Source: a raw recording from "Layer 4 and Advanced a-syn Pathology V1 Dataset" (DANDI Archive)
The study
Alpha-synuclein preformed fibrils, which seed Lewy-like aggregates, were injected into mouse primary visual cortex (V1). Neuronal calcium was then imaged in living mice, for layer 4 at 3-6 months after injection, and in another mouse line at an advanced stage of pathology.

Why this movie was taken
It is one of many runs in the collection, not chosen for its content. It is a spontaneous activity run in live Scnn1a-Cre:GCaMP8s mouse 1780, 400 µm deep, 3 months after injection; the file does not say whether this mouse got fibrils or was a control. Two-photon imaging shows GCaMP8s, mainly in layer 4 excitatory neurons; it brightens when they fire and does not label aggregates. Left: fluorescence, fixed contrast. Right: the same field as dF/F over each pixel's 30th percentile in this clip, black 0% to white +62%; fine speckle is noise and embossed edges are tissue motion. The clip is a 59.6 s excerpt (raw frames 1359-1958 of 3000, 10 per second), 4 averaged per frame, so 0.4 s apart. Frames were downsized, rigidly aligned (shifts up to 5 px) and smoothed; bleaching is uncorrected. Scale is not recorded; the view may be rotated or mirrored.

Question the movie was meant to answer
Without a stated visual stimulus, which cells in this field change in calcium, when, and how much do they act together?

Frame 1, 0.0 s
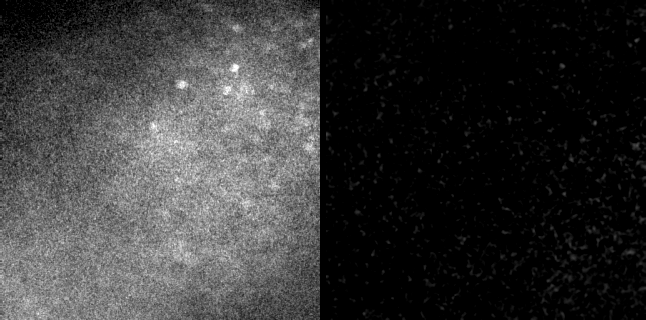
Layer 4 excitatory neurons of mouse V1 receive visual input from the thalamus, excite one another, and pass activity on to the upper layers while local inhibitory cells restrain them. When one of them spikes, calcium enters through voltage-gated channels and binds GCaMP8s, which brightens within tens of milliseconds and fades over a few hundred, so one 0.4 s frame merges closely spaced spikes. With no stated stimulus, firing here should reflect ongoing thalamic and recurrent drive and the animal's arousal state. In other work, alpha-synuclein aggregates disturb synapses and neuronal activity, but this mouse's treatment is unknown and GCaMP does not show aggregates.

The network is near its resting level now: the dF/F map holds only faint speckle, with no clear cell-sized transient. A handful of somata stand out in fluorescence yet are dark in dF/F, so they are near their own baselines; their brightness probably reflects more indicator or higher resting calcium, rather than a fresh burst. The haze around them probably combines labelled neuropil with out-of-focus light at 400 µm. The slightly denser speckle on one side of the field, where fluorescence is not conspicuously raised, could be noise or weak neuropil activity; one frame cannot separate them.

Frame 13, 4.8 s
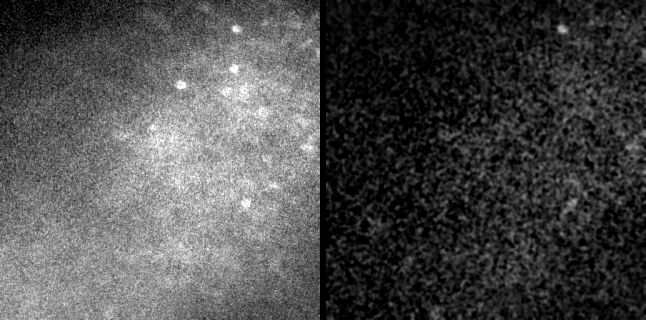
Single layer 4 neurons are now firing in turn above a fluctuating background, rather than the whole population bursting together. A cell at the field's edge shows a modest calcium rise from 1.2 s, and a second edge cell joins it from 2.0 to 3.2 s, reaching about 30% dF/F at 2.8 s. At 4.0 s two well-separated somata brighten in the same frame, one of them already bright at the start. By 4.8 s that one has returned near baseline and the other has dimmed, while a third cell near the first has risen. Each transient probably reflects a few spikes or a brief burst, its fall marking calcium clearance and indicator unbinding. One shared frame could be chance or common input.

The diffuse signal also rises at 2.0 to 2.8 s, is gone by 3.6 s, then climbs again by 4.8 s, most clearly on the soma-rich side. Many weakly active dendrites and axons, perhaps driven by a change in arousal, could produce this. Slight axial brain movement could too, so it is not yet evidence of synchronous firing.

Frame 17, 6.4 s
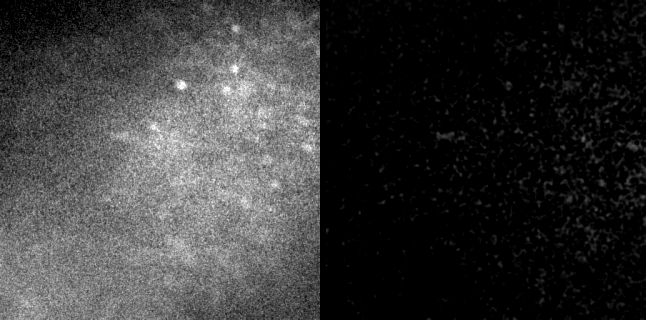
The network has passed through a brief active spell and settled back toward baseline. The neuron that was brightest at 4.8 s fires more strongly, its calcium peaking at 5.2 to 5.6 s, dropping sharply by 6.0 s and nearly gone by 6.4 s. That plateau, longer than a single-spike GCaMP8s response should last, probably reflects continued spiking that then stopped, letting pumps and buffers clear the calcium. Two neighbouring somata rise weakly at 5.6 to 6.0 s, and an edge cell keeps a small elevation throughout, so participation is uneven.

The diffuse signal stays high until 5.6 s, then collapses almost everywhere within 0.8 s, lasting longest on the soma-rich side. Falling together with the main cell, it could mark withdrawal of shared thalamic or arousal-related drive from many fine processes. However, it also falls in the cell-poor region, so a change in collected light is possible too; the same somata stay in view, which gives little support to a focal shift. Coordinated firing is not established.

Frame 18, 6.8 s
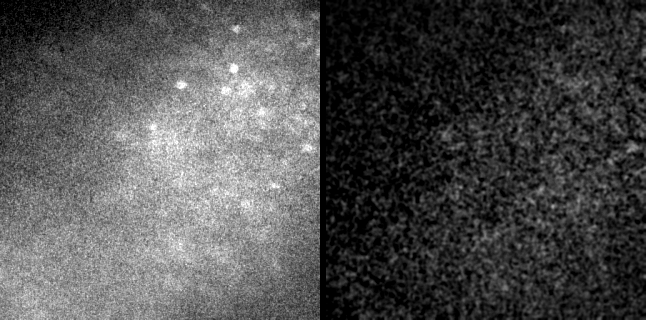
The diffuse signal has rebounded across the field within 0.4 s, but no layer 4 soma fires clearly with it. The dF/F map goes from sparse speckle at 6.4 s to a broad, low haze at 6.8 s, averaging about 8% dF/F, densest on the soma-rich side but also present in the cell-poor region. The edge cell keeps its small elevation, and the neuron that led the last spell is only faintly raised.

A renewed wave of subthreshold or sparse input could do this, since calcium in many fine axons and dendrites can rise while few labelled somata spike strongly. GCaMP8s is fast enough for such a step. At 400 µm much of this light may also come from above the focal plane; in other mice with densely labelled V1, out-of-focus light matched in-focus light at 450 µm (PMC6984806). A change in light collection is possible too. Brain movement gains no support here: the same somata stay in view and the field has not moved sideways. The repeated swings of haze without matching somatic transients therefore weaken the case for coordinated firing among the labelled cells.

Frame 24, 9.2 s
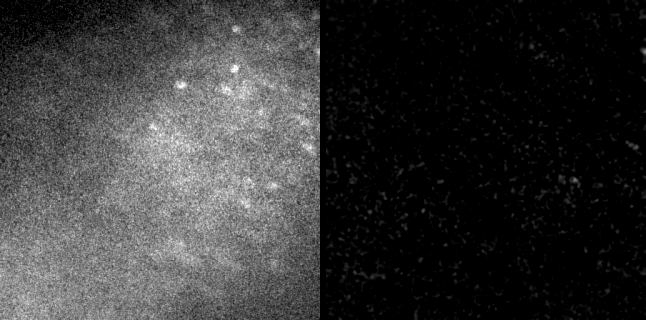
One layer 4 neuron at the field's edge now fires through much of a diffuse active spell, while most labelled somata stay near baseline. Its calcium rises by 7.2 s, is highest around 8.0 to 8.8 s and remains slightly raised at 9.2 s; it is the second of the two edge cells, the one that also rose at 2.0 to 3.2 s. The sustained rise probably reflects repeated spiking. A few other somata brighten weakly at 7.2 s or later, and a small one on the soma-rich side stands out at 8.8 to 9.2 s, so they do not fire as one group.

The haze fluctuates, strengthens again at 8.4 s, weakens by 8.8 s and has collapsed by 9.2 s. Loss of shared input to fine processes could contribute. But the cell-poor region darkens too, and most of the field drops to or below its baseline within one frame, which a change in light collection could also produce. The same somata remain visible, so a focal shift is not indicated. The edge neuron's signal above its own surroundings also halves between 8.8 and 9.2 s, so its fall is not just the haze fading.

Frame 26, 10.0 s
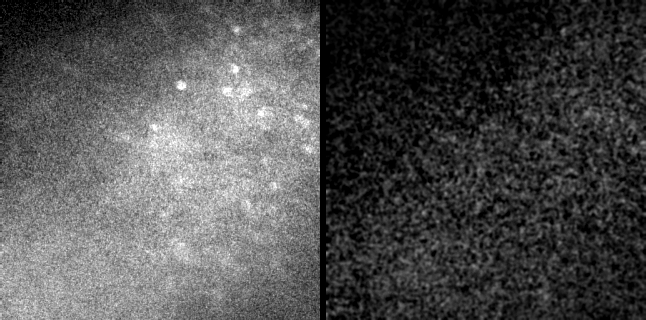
The field has dipped to a trough and rebounded, with only slight, unsynchronised changes in individual layer 4 neurons. At 9.6 s dF/F is even emptier than at 9.2 s, yet one bright soma rises weakly, then is lost in the haze at 10.0 s. The small soma noted at 9.2 s is already gone, and the edge neuron fades to a trace before it too becomes indistinct, consistent with its spiking having stopped and calcium being cleared.

At 10.0 s haze returns within one frame, weakest in the cell-poor corner, while only one other soma on the soma-rich side stands slightly above it. Renewed input to many fine processes could favour the labelled tissue this way. The field moves sideways only slightly in this frame and the visible somata stay the same, so movement is a weak explanation for so large a rebound, and a field-wide change in collected light remains possible. Shared firing of the labelled cells remains unproven.

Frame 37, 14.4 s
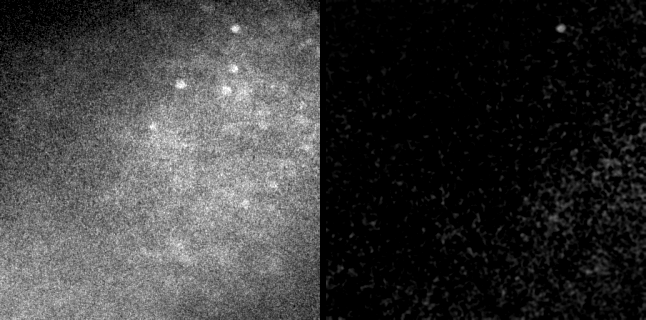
One layer 4 neuron near the field's edge fires again while most of the network sits at or below baseline. It is the cell that led the spell at 5.2 to 5.6 s. Its calcium is slightly raised at 13.6 s, peaks at 14.0 s at about 40% dF/F and still stands out at 14.4 s, when the haze has collapsed, while neighbouring somata stay flat in dF/F. Focus alone is a weaker explanation: a similar fall in haze at 12.8 s did not brighten this cell. A few spikes or a brief burst, driven by input that its labelled neighbours did not share or did not respond to, probably explains the rise. A different soma on the soma-rich side brightens briefly at 10.4 s and again at 13.2 s, before this cell peaks.

The haze itself is weaker at 10.8 s, strong by 11.6 s, low at 12.8 s, back at 13.2 s and nearly gone by 14.4 s, lingering on the soma-rich side. A small spot among sparser cells shows at 12.0 and 13.6 s, but not at 12.8 or 14.4 s, so it comes and goes with the haze. Shared input to fine processes, a field-wide change in light or slight tissue movement could do this. Individual firing is therefore clearer than coordination.

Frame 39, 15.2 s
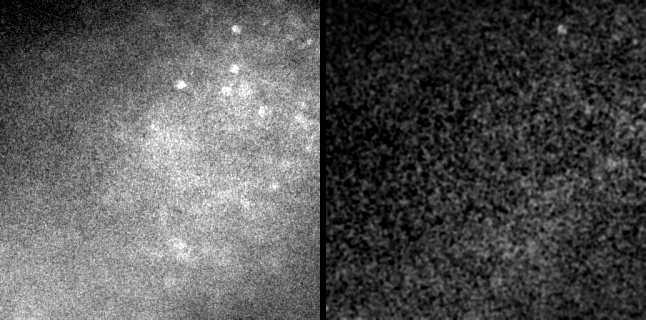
The layer 4 neuron that fired at 14.4 s loses most of its calcium signal by 14.8 s, then rises again, more weakly, at 15.2 s. The quick fall fits the end of a few spikes, and the return probably reflects a second small group of spikes. Its signal is high with little haze, low with moderate haze and raised again with strong haze, so a simple gain or loss of diffuse light does not explain it, although focus could still affect its size.

A different soma on the soma-rich side brightens at 14.8 s, just as the first fades, and is harder to separate from its surroundings by 15.2 s. These two cells therefore do not share one time course.

The haze builds over 0.8 s, modestly at first and then across nearly the whole field, including sparsely labelled tissue. Renewed input to many fine processes could contribute, but so could another focal shift; most somata still show no clear transient of their own.

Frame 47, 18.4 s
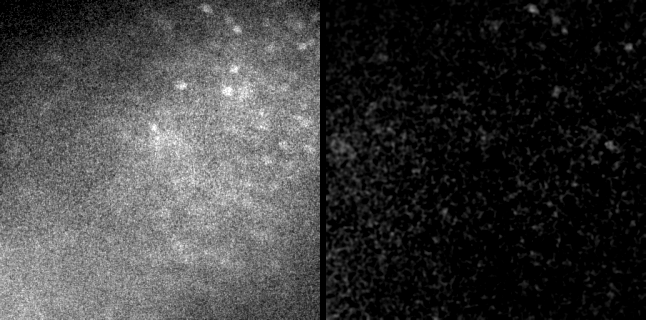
Individual layer 4 neurons keep firing at different times, and then several scattered cells appear together. A soma on the soma-rich side jumps in calcium between 15.2 and 15.6 s, is much weaker by 16.0 s and leaves only a trace at 16.8 s, consistent with a few closely spaced spikes followed by clearance. The neuron that fired at 14.0 to 14.4 s does the opposite: faint at 15.6 s, bright again at 16.4 s, then weaker. A third soma rises at 17.2 s, peaks at 17.6 s and is lost in the next two frames. This staggering argues against one shared burst.

The haze thins at 15.6 s, returns by 16.0 s, then fades from 17.6 s and has nearly gone at 18.4 s, this time lingering on the sparsely labelled side. In that frame several scattered somata stand out, including two near the field's edge that have risen together since 17.6 s, while others lose fluorescence. Near-simultaneous firing of that pair is possible. A small shift of the imaged plane could also exchange the visible cells, but most of the field looks unchanged, so neither reading is secure.

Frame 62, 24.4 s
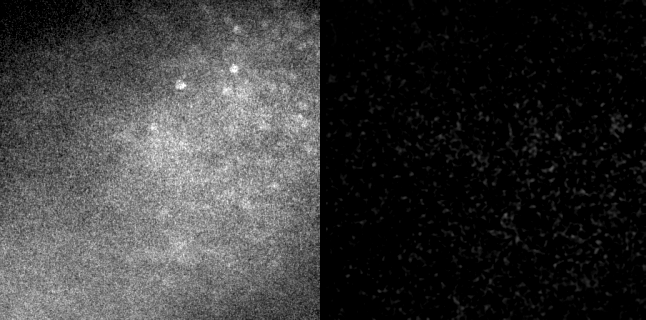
Layer 4 neurons keep firing singly or in twos while most of the population stays quiet. A soma on the soma-rich side is raised at 19.2 s and back near baseline by 20.4 s, when two other somata nearby stand about 10% above their surroundings while the rest of the field sits at or below baseline. They are the two cells that fired in turn at 15.6 and 17.6 s, so they are recurrently active. Brightening against that trough probably reflects a few spikes in each. One of the pair is still faintly raised at 21.6 s, but both have lost their signal by 22.4 s. Another soma near the field's edge rises at 21.6 to 22.0 s, and a bright neuron that was nearly flat until then rises weakly at 22.0 and 23.2 s. Apart from that pair, which could share local input or coincide by chance, the cells take turns.

The haze spreads across nearly the whole field at 21.6 s, is almost absent at 22.4 s, partly returns at 23.6 s and by 24.4 s is only a trace, mainly on the soma-rich side, with no clear somatic transient. That uneven remnant could be weak neuropil input. The full-field swing could be broader neuropil input or a change in collected light; the visible cells give little sign of a focal shift.

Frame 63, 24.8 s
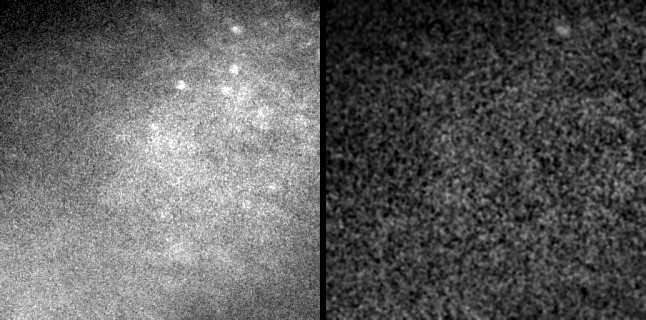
One labelled layer 4 neuron near the field's edge gains calcium as the diffuse signal surges, while most somata show no clear transient of their own. It is the cell that fired at 14.0 and 16.4 s. Visible but flat in dF/F at 24.4 s, it is brighter at 24.8 s and is the only soma standing clearly above the haze. A few spikes probably explain the rise, which the other bright somata nearby do not share.

The haze, a trace on the soma-rich side at 24.4 s, now covers nearly the whole field at an average of about 13% dF/F, including sparsely labelled tissue, and is weakest in the cell-poor corner. The earlier uneven signal may have been the start of this larger swing. Shared drive to fine processes is a plausible cause: in layer 2/3 of mouse V1, neuropil activity is coherent over at least 200 µm, far more than activity between cell bodies (PMC5519560). A change in collected light could also do it. A focal shift is less likely, because the same somata stay in view across the step. One responding cell is not evidence of a population burst.

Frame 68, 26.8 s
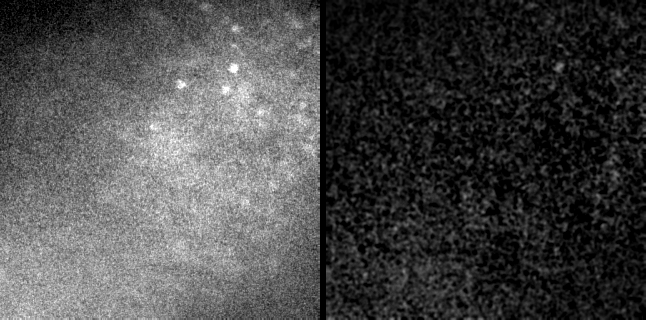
Layer 4 neurons continue to take turns rather than firing as a group. The cell that rose at 24.8 s has weakened by 25.2 s, consistent with a few spikes followed by clearance, and is only weakly raised again at 26.0 s. A second neuron, in the soma-rich corner, starts to rise at 25.2 s, stands out at 25.6 s, peaks at 26.0 s at almost 30% dF/F and has faded by 26.8 s. By then a third soma, the bright one that rose weakly at 23.2 s, is modestly raised while its bright neighbours stay near baseline. A few spikes are a likely cause, since a shared gain in light or focus should have lifted its neighbours too.

The haze drops by 25.6 s, recovers by 26.4 s, then falls again by nearly half at 26.8 s, lingering mainly on the sparsely labelled side. Because it falls while individual cells rise, it does not track their firing; fluctuating neuropil input or a change in light collection remains possible.

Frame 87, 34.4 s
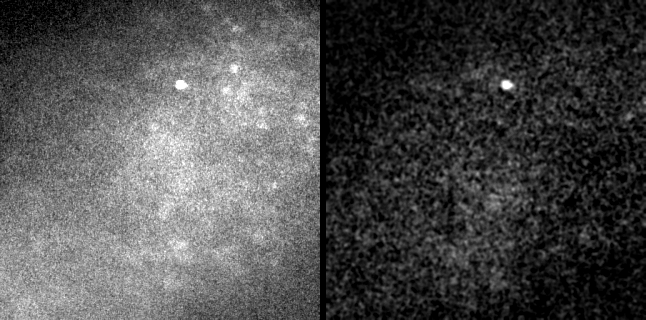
One layer 4 neuron fires a strong burst while most labelled neighbours stay near baseline. This soma, bright throughout, is flat in dF/F at 33.2 s, slightly raised at 33.6 s, and at the top of the scale, at least about +60%, by 34.0 s and still at 34.4 s. Several closely spaced spikes probably explain this, from strong local or thalamic input that few neighbours shared or responded to. Nearby bright somata keep or lose brightness in the same frames, so neither focus nor a general gain in light accounts for a rise this large and local. One other soma near the field's edge rises to about 30% at 34.0 s, as it did at 32.4 s, and is weak again by 34.4 s; a shared onset could be common input or chance.

Before that, weaker activity passes between cells: the soma raised at 26.8 s is flat by 28.0 s, one in the soma-rich corner is raised at 28.8 to 29.2 s, and another near the edge is raised from 32.4 to 33.2 s but gone by 34.0 s.

The haze is almost absent at 28.0 s, broad at 32.0 s, sparse at 33.2 s and back at 34.0 to 34.4 s, densest mid-field. That patch could be active neuropil or out-of-focus cells; the burst accompanies it, but no group of somata joins in.

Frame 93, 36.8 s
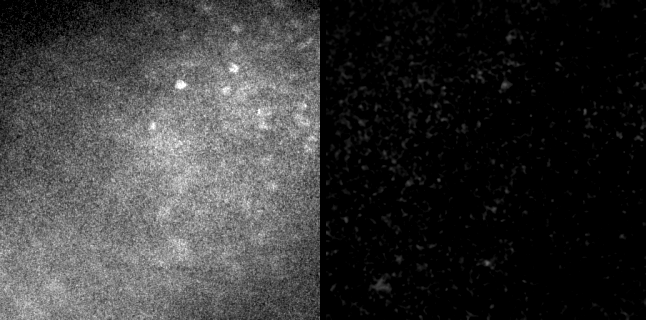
The layer 4 neuron that burst at 34.0 s fires in two separate episodes while its labelled neighbours stay near baseline. Its calcium falls steeply by 34.8 s and reaches a low of about 24% dF/F at 35.2 s, without returning to baseline. It begins to rise again at 35.6 s, jumps back to the top of the scale at 36.0 s, fades at 36.4 s and is almost gone by 36.8 s. The fresh rise points to a second group of spikes rather than slow clearance of the first. Recurrent or thalamic input could have driven both.

A broad, blurred patch far from this cell, in sparsely labelled tissue, emerges by 35.6 s, strengthens through 36.4 s and is still faintly raised at 36.8 s. It is probably an out-of-focus soma or a local tangle of active processes, and its gradual course differs from the neuron's two peaks.

The haze withdraws first from part of the soma-rich side, recovers partly elsewhere, then collapses at 36.8 s. Such uneven withdrawal could be changing neuropil input or slight tissue movement; no population burst appears.

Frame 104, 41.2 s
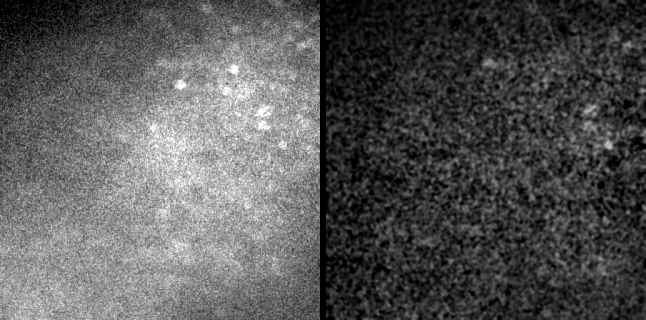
Two adjoining layer 4 neurons on the soma-rich side, and then others, gain calcium at staggered times while the other bright somata stay near baseline. The lower of the adjoining pair is flat at 37.6 s, when the field is almost silent, and rises to about 30% dF/F at 38.0 s with haze still sparse. It peaks at 39.2 s and is only a trace by 40.8 s. A run of spikes, followed by calcium clearance, probably explains this. A cell at the field's edge also rises at 38.0 s and lasts to about 39 s, so the two onsets coincide, by shared input or chance.

At 41.2 s the pair's upper member becomes the brighter of the two, as a third nearby soma jumps to about 40% and an edge cell and a distant soma reach about 30%. Shared input could link them, and this is the widest joint onset so far. But the haze surges in the same frame, adding about 11% to everything, and dark embossed spots beside the third soma suggest movement, so how much is firing is uncertain.

The blurred patch in sparsely labelled tissue vanishes at 37.6 s, returns by 38.4 s and is lost after about 40 s, following the haze rather than any one cell.

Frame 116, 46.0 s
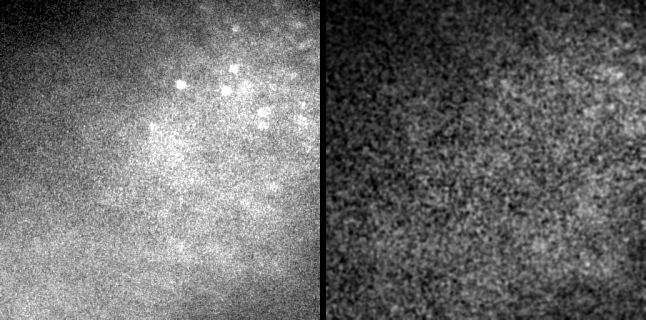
The lower of the two adjoining layer 4 neurons now fires for about 4 s with two peaks while most labelled neighbours stay near baseline. Its calcium reaches about 55% dF/F at 42.0 to 42.4 s, falls to about 34% at 42.8 s without returning to baseline, then climbs to a second peak of about 50% at 44.4 s and declines through 45.6 s. Two groups of spikes, with some firing between them, probably explain this. The dip between the peaks is also seen relative to the cell's own surroundings, so the haze does not create it.

The third soma is raised at 41.6 to 42.4 s and more faintly through 44.4 s, so its earlier rise was probably not just movement; the two cells may share some input, and their traces partly follow each other. The upper partner nearly disappears even in fluorescence from 42.8 to 44.4 s and returns by 45.2 s, so focus may have contributed to its earlier brightening. The corner cell that was active at 25 to 29 s rises again at 44.8 s.

At 46.0 s haze floods the field, the strongest of the clip at about 18% dF/F and densest on the soma-rich side, and one soma near the edge rises with it. Shared neuropil input or a change in light could do this; no clear population burst of somata accompanies it.

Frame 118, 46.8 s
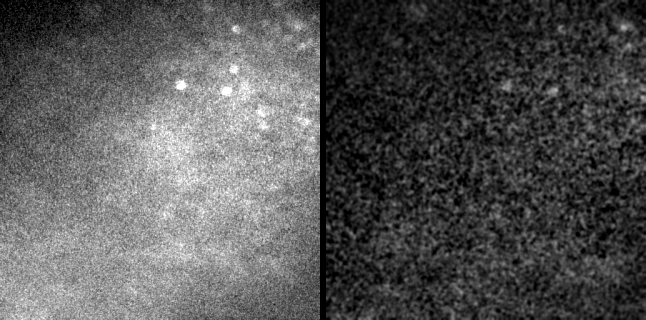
Several scattered layer 4 neurons stand out together at 46.8 s as the haze thins, but this is still weak evidence for a shared burst. Two of the steadily bright somata, the cell in the soma-rich corner and, more faintly, a soma near the field's edge reach about 25 to 33% dF/F, each 12 to 21% above its surroundings. Most are faintly raised at 46.4 s, one bright soma and the corner cell among them, so the signals grow over two frames rather than starting in one. A few spikes in each, from common input, could do this.

Another bright soma close to the two dims only as much as its surroundings, and most of the visible structure is unchanged, so an axial shift is not clearly shown. The remaining haze also lifts every cell's dF/F by about 10%, which exaggerates the overlap.

The haze falls in two steps over 0.8 s from its peak but remains substantial, thinning first around the bright somata and lingering in the sparsely labelled tissue. It weakens as these cells rise, so it again fails to track cell firing. Fading neuropil input may still contribute.

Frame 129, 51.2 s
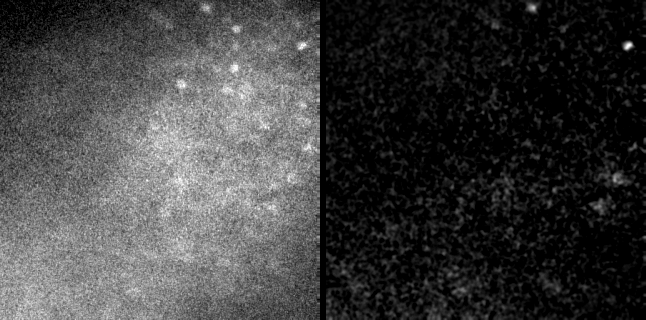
The layer 4 population now shows its widest overlap so far, then a strong burst in one neuron and a staggered run of smaller events. At 47.2 to 47.6 s five of the visible somata are raised together, two of them bright throughout. One of these, the same neuron that burst at 34.0 and 36.0 s, reaches the top of the dF/F scale at 48.0 s, stays there through 48.8 s, is still near 57% at 49.2 s and falls to 27% at 49.6 s, consistent with a burst of spikes and calcium clearance. A second soma, the cell active at 5.2 and 14.0 s, jumps one frame later, at 48.4 s, to 50%, and rises again at 50.0 s. They may share input, though the order and one coincidence leave chance open.

Several somata on the soma-rich side are then modestly raised at 50.4 s. One of them brightens strongly by 51.2 s as its neighbour fades, so they do not fire as a unit.

The brain shifts sideways at 47.6 s and stays displaced throughout, and other bright somata dim as new ones appear, so the imaged plane has probably changed as well. That alone hardly explains the strongest transients, but it makes the extra visible cells weaker evidence of joint firing. The haze thins over about 2 s after the burst, which could include waning neuropil input.

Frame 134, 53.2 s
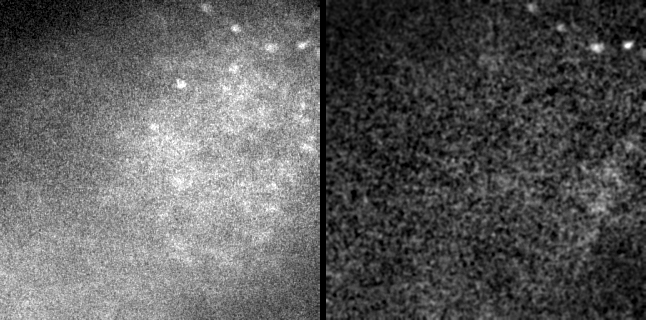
A set of layer 4 neurons now overlaps in activity, though its members start and stop at different times. The soma that brightened by 51.2 s stays strongly raised for the full 2 s, peaking around 52.8 s. This is too long for one brief burst, so it probably keeps spiking. A cell at the field's edge dips at 51.6 s, peaks around 52.4 s at about 58% and has dropped to about half that by 53.2 s. A third between them, the cell that joined at 48.4 s, is raised again at 52.4 to 52.8 s, and a fourth, the neighbour that had faded by 51.2 s, jumps again at 53.2 s. Shared local or thalamic drive could recruit them unevenly.

A blurred patch elsewhere on the soma-rich side persists and broadens, probably out-of-focus cells or active neuropil. The haze is nearly absent at 51.6 s, then builds over about 1.6 s. Rising neuropil input fits this slower ramp. The brain is still displaced sideways, by less at the end of the interval, so some cells may be visible only because the plane has moved. The sustained cell was already bright in the trough, so haze does not explain it.

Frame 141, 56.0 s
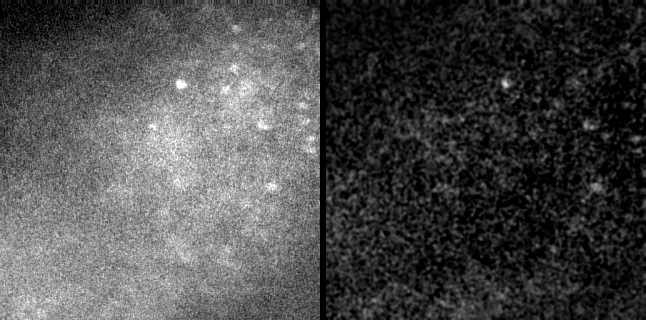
The overlapping activity ends in sequence, and weaker, scattered layer 4 signals replace it. The sustained neuron goes first: it drops to about 39% dF/F at 53.6 s, is only faintly raised at 54.0 s and is gone by 54.4 s. The neuron that jumped at 53.2 s peaks at 53.6 s, still stands at about 35% at 54.0 s and has mostly faded by 54.4 s. Their spiking probably stopped at slightly different times, letting calcium clear. Both also fade in fluorescence as the tissue moves from a sideways to a different, lengthwise displacement around 54 s, so a change of imaged plane may have sharpened the drop.

The blurred patch on the soma-rich side resolves into two spots at 53.6 s. One becomes a distinct soma, raised from 54.4 s, clearest at 55.2 to 55.6 s and still raised at 56.0 s, which supports out-of-focus cells over neuropil alone. A few others appear briefly at 54.8 to 55.2 s. The plane change could explain much of this, with some firing possible.

The brightest soma is modestly raised on and off from 53.6 s and strongest at 56.0 s, when the lower of the two adjoining neurons reappears in dF/F. The haze, already reduced by 53.6 s, does not return, so a broad surge does not explain these signals. No population burst appears.

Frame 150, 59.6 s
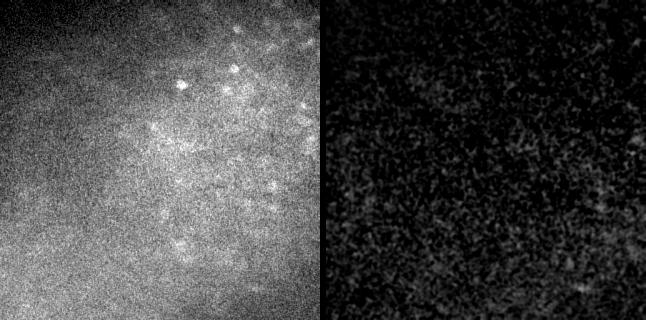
Two neighbouring layer 4 neurons on the soma-rich side fire in close succession, then the field falls nearly silent. One, indistinct at 56.0 s and faint at 56.4 s, reaches the top of the dF/F scale by 56.8 s, stays there at 57.2 s and is weaker at 57.6 s. Its neighbour near the edge is modestly raised at 56.8 s and peaks at 57.2 s. A third edge cell, raised on and off since 54.4 s, is brightest at 57.6 s. Shared input or local excitation could recruit them in turn. But the tissue is displaced farthest at 56.4 s and settles back over the next second, so a change of imaged plane may have added to all three rises. The brightest soma stays modestly raised through 57.2 s, then returns to baseline.

The haze rises with this firing, is still broad at 57.6 s, drops steeply by 58.0 s and is almost absent at 58.4 to 59.2 s. Calcium clearance can explain the cells' decline, but the field-wide drop probably has another cause, such as less neuropil input or less collected light. At 59.6 s only weak haze returns. Across the clip, firing is mostly single or loosely clustered, with no clear population burst.

